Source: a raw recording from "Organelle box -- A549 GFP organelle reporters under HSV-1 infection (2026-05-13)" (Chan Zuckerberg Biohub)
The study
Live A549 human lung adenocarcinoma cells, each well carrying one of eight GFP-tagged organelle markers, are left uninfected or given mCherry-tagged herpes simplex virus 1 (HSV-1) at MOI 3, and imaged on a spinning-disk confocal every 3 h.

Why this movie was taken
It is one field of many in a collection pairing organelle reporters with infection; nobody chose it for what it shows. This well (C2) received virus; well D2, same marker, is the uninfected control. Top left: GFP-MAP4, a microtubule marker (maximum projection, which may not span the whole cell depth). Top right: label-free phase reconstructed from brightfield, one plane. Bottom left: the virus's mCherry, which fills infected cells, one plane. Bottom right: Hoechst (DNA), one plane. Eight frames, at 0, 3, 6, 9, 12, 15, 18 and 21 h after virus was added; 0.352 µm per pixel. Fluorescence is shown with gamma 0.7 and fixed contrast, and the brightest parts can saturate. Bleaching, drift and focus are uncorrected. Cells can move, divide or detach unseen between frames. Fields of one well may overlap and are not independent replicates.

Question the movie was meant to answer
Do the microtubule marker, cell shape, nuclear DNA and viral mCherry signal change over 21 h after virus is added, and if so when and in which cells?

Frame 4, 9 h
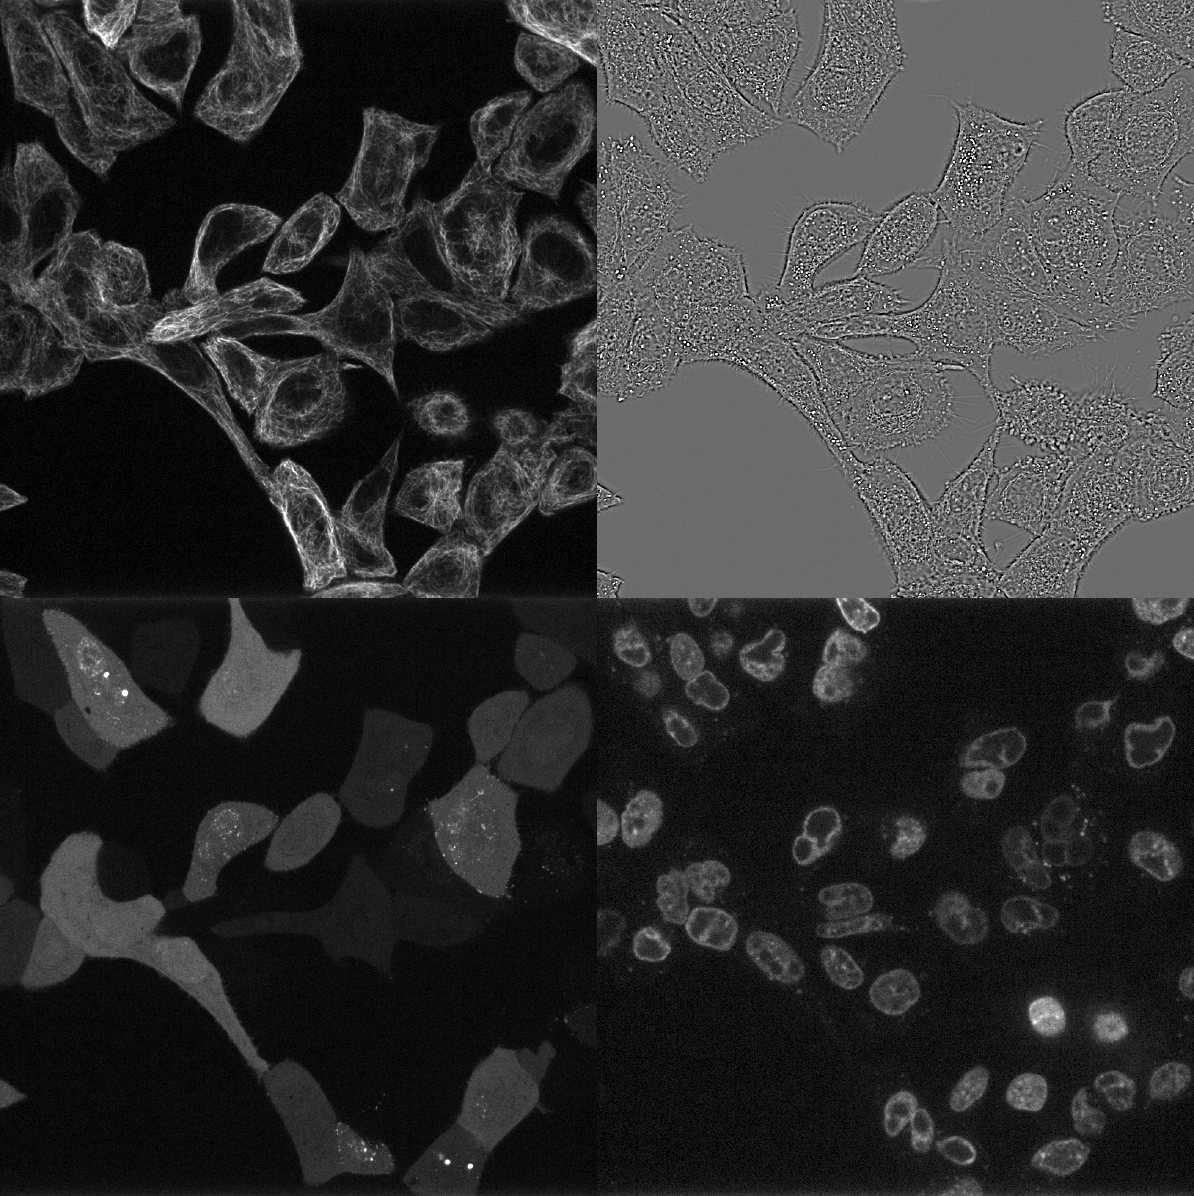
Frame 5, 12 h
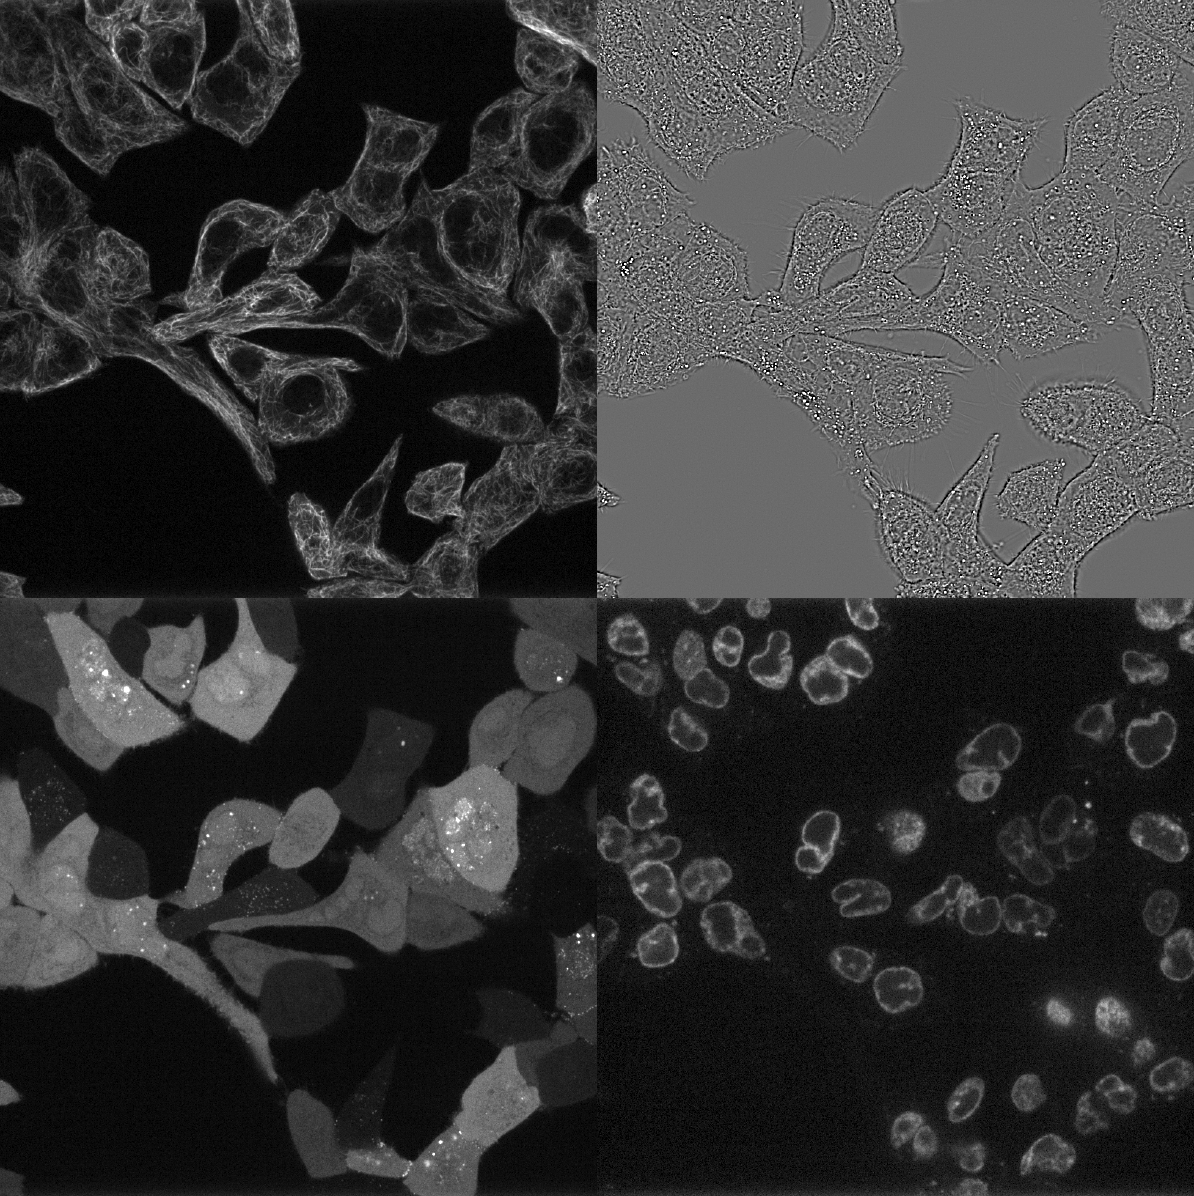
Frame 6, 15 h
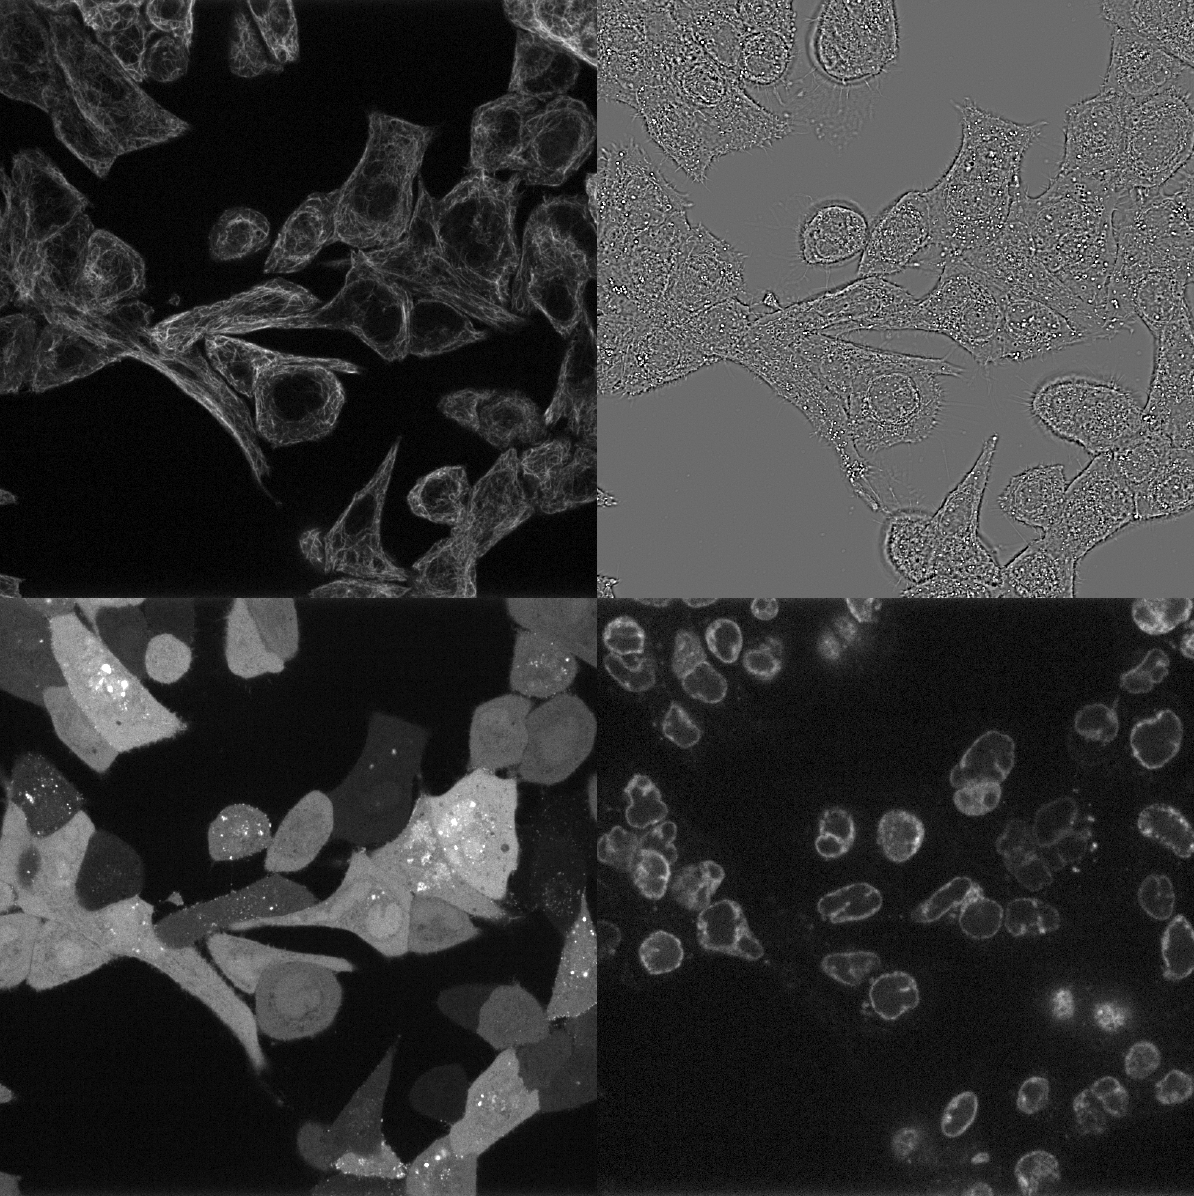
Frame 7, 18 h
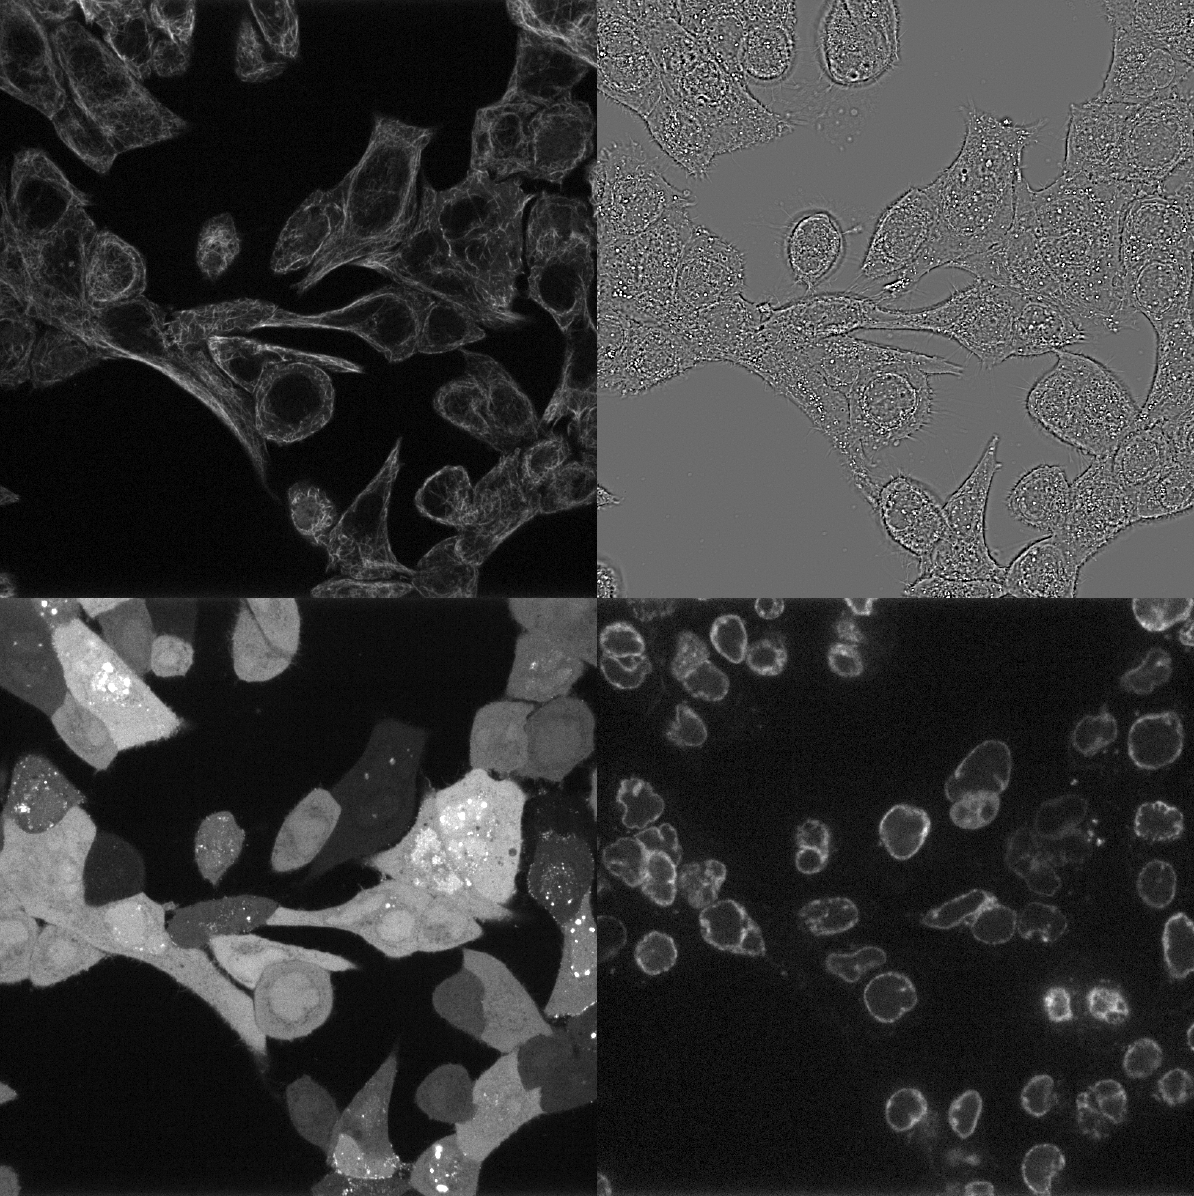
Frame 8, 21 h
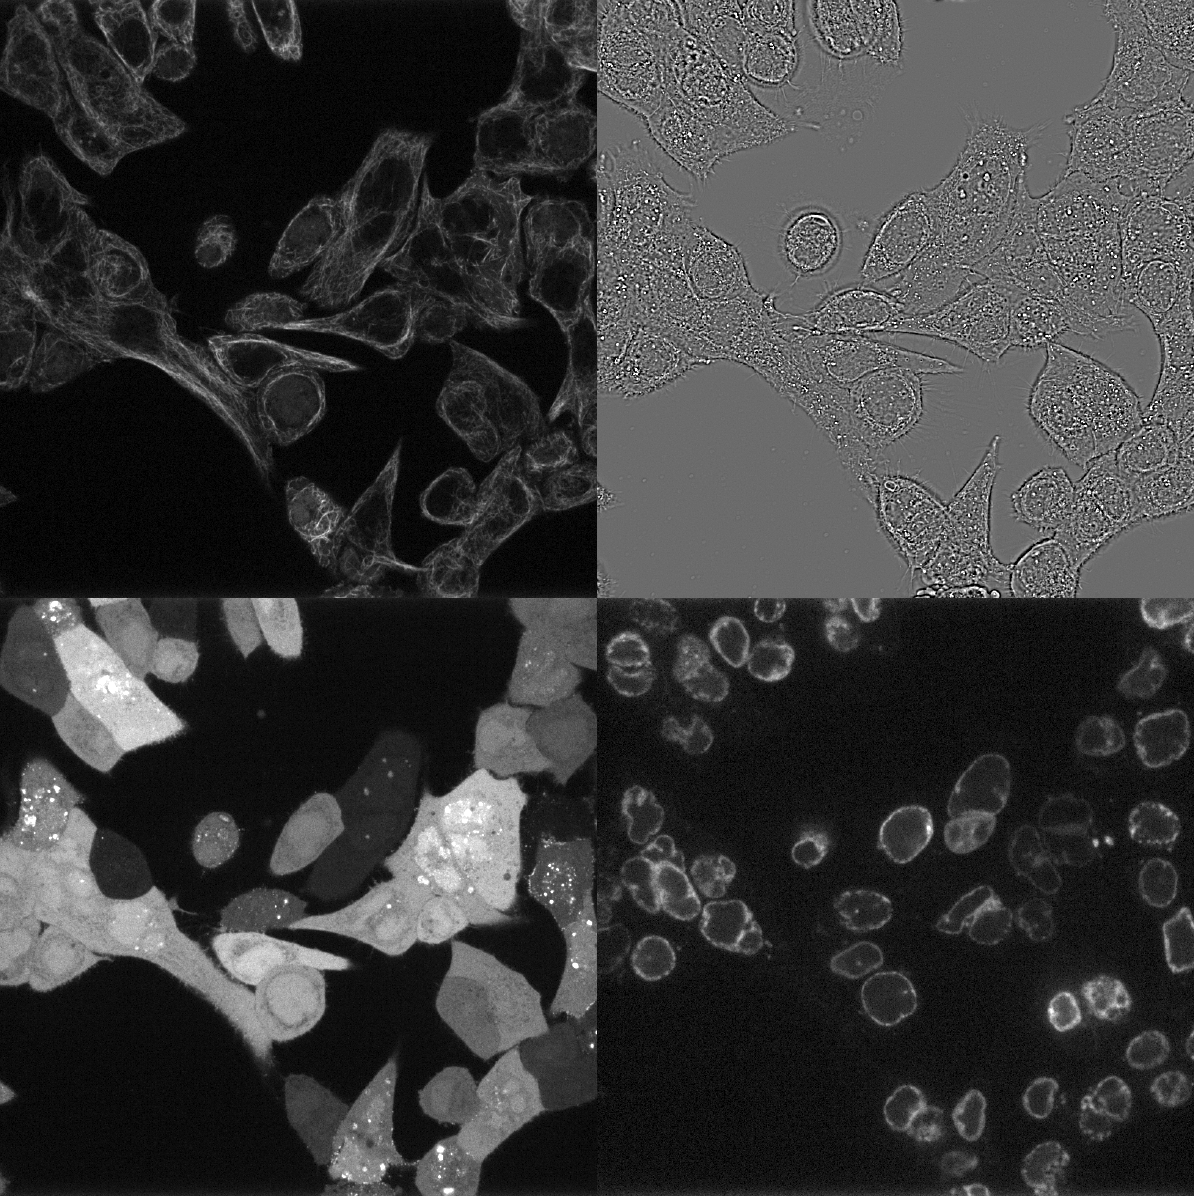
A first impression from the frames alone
MAP4 enters nuclei that had excluded it while the Hoechst rim stays closed. Frames (and note measurements): nuclear MAP4 rises about threefold between 18 and 21 h in the round cell, whose nuclear section had enlarged, and similar filling occurs in other cells including one at 18 h. Established: HSV-1 can alter pores and the envelope. Inference: a large, normally excluded microtubule protein is leaking in, is released from microtubules and imported, or is cleaved to a GFP-bearing fragment. The maximum projection could instead add signal from above the nucleus.

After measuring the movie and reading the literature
Microtubule marker abruptly fills some herpes-infected nuclei
Late in herpes simplex infection, ten tracked nuclei (eight of them clear) that had been dark for the microtubule marker GFP-MAP4 filled with its signal within one 3-hour interval while the ring of DNA at the nuclear edge was still there; none of the tracked uninfected nuclei did so, and the cause is untested.

MAP4 binds microtubules and is normally kept out of the interphase nucleus (established knowledge). The essential caution comes first: GFP is a maximum projection, and the deciding tests (mid-nuclear planes, inert reporter, lamin imaging, GFP blot) cannot be run here.

The round cell beside the long tail keeps a dark nucleus to 18 h and is evenly filled at 21 h: nuclear GFP 18, 11, 15, 62 from 12 to 21 h. The signal is flat from inside the Hoechst rim to the centre, and the rim is present in 15 of 16 sectors. This was the only automated event in the main movie; its other filled nuclei are identified by eye.

Across four infected fields, 10 of 154 late links starting from a dark nucleus step to uniform GFP, against 0 of 117 time-matched links in two uninfected fields. Eight events are clear; two in C2_12 carry streaks. Six come from C2_11; without it the count is 4 of 101 against 0 of 117. Dropping the smoothness condition gives 18 of 154 against 4 of 117, so brightening alone is not specific. One infected well is compared with one control well. Among ten events, seven were re-measured later and all stayed above their dark level; ten of ten had a mostly bright rim when filled, though one later lost it. Uniform MAP4 over DNA in controls is otherwise mitotic, with condensed chromosomes.

Sister cells separate release from entry in one direction. Two C2_11 cells have diffuse cytoplasmic GFP yet nuclei near 10, and two of the ten events showed haze round a dark nucleus one frame before filling. Conversely, filaments remain clear at filling in about six of ten by eye. So diffuse cytoplasmic MAP4 is not enough, and another change is needed (inferred). The same cells, and the smooth texture, argue against projection; strongly red nuclei that stay dark in GFP exclude bleed-through.

The preferred cause, about even odds, is loss of nuclear exclusion. Wild-type HSV-1 dilates pores to 400 nm at 16 h in fixed Vero cells (PMC6584977), the nearest paper opened. Left as new is the live inward appearance of a host protein signal in single cells. Cleavage, import or retention remain possible. Against a simple tear, nuclei did not grow more at the step (p = 0.94), and perinuclear loss was not significant (p = 0.06). Nuclear mCherry was already present, and Hoechst marks chromatin rather than membrane.

The record reports no result. Ten searches found no report of MAP4 entering nuclei in HSV-1 infection, which is weak evidence of novelty.

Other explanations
Exclusive estimates with the 50% above.
1. Regulated import, export block or retention, about 18%. For: nuclear level at or above inter-filament cytoplasm. Against: nothing here excludes it.
2. Cleavage to a small GFP-bearing fragment, about 17%. For: would fill evenly. Against: no direct evidence; needs cleavage within an interval. Untested.
3. Projection of diffuse or filamentous GFP above or below the nucleus, about 8-10%. For: it is a maximum projection, 4 of 117 control links brighten through filaments, and both C2_12 events have streaks. Against: smooth plateau, texture unlike control overlays, and haze-filled cells with dark nuclei.
4. Mitosis, death or other envelope breakdown, about 5-7%. For: mitotic control cells are uniform over DNA, and the C2_7 nucleus later loses its rim. Against: 10 of 10 had a mostly bright rim at filling; seven of seven re-measured stayed filled in a later frame.
5. Bleed-through, saturation or gamma, below 2%: measured against.

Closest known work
Nearest: PMC6584977 (opened, passages): fixed Vero cells; HSV-1 dilates pores to 400 nm versus 90-140 nm mock at 16 h, dependent on Us3. Same: late damage to the nuclear boundary. What is left as new: live, per-cell inward appearance of a host cytoplasmic protein signal; the passages read do not report it.
PMC5378911 (opened, passages): marginalised chromatin with gaps and enlarged nuclei; no leakage test in passages read.
PMC2882321 (opened, passages): ICP0 dismantles microtubules in Vero cells; no MAP4 passage returned.
PMC3814595 (opened, passages): review; passive limit about 20-40 kDa, viruses disturb transport.
PMC4306828 (opening only, checks, not opened): Us3 and capsid translocation.
A study of pore gating in HSV-infected cells, recalled from memory, was not returned by a search on its topic; it was not tested and could count against a general leak.

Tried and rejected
Population nuclear GFP or ratio: dominated by filaments; D2_7 drifts up too. Single-frame uniform-nucleus rule: catches mitotic cells and filament mats in controls. Replaced by linked steps, which recover the visible round cell but miss overlaid, mis-segmented or untracked cells, so 10 of 154 is no prevalence. Brightening without smoothness: 18 of 154 vs 4 of 117, so not specific alone. Growth at the step: p = 0.94. Perinuclear loss: p = 0.06. Controls are unbalanced: 90 of 117 links are from D2_4; D2_7 contributes only 27 because filaments cover nuclei. Not done: other organelle markers, four remaining D2 fields.

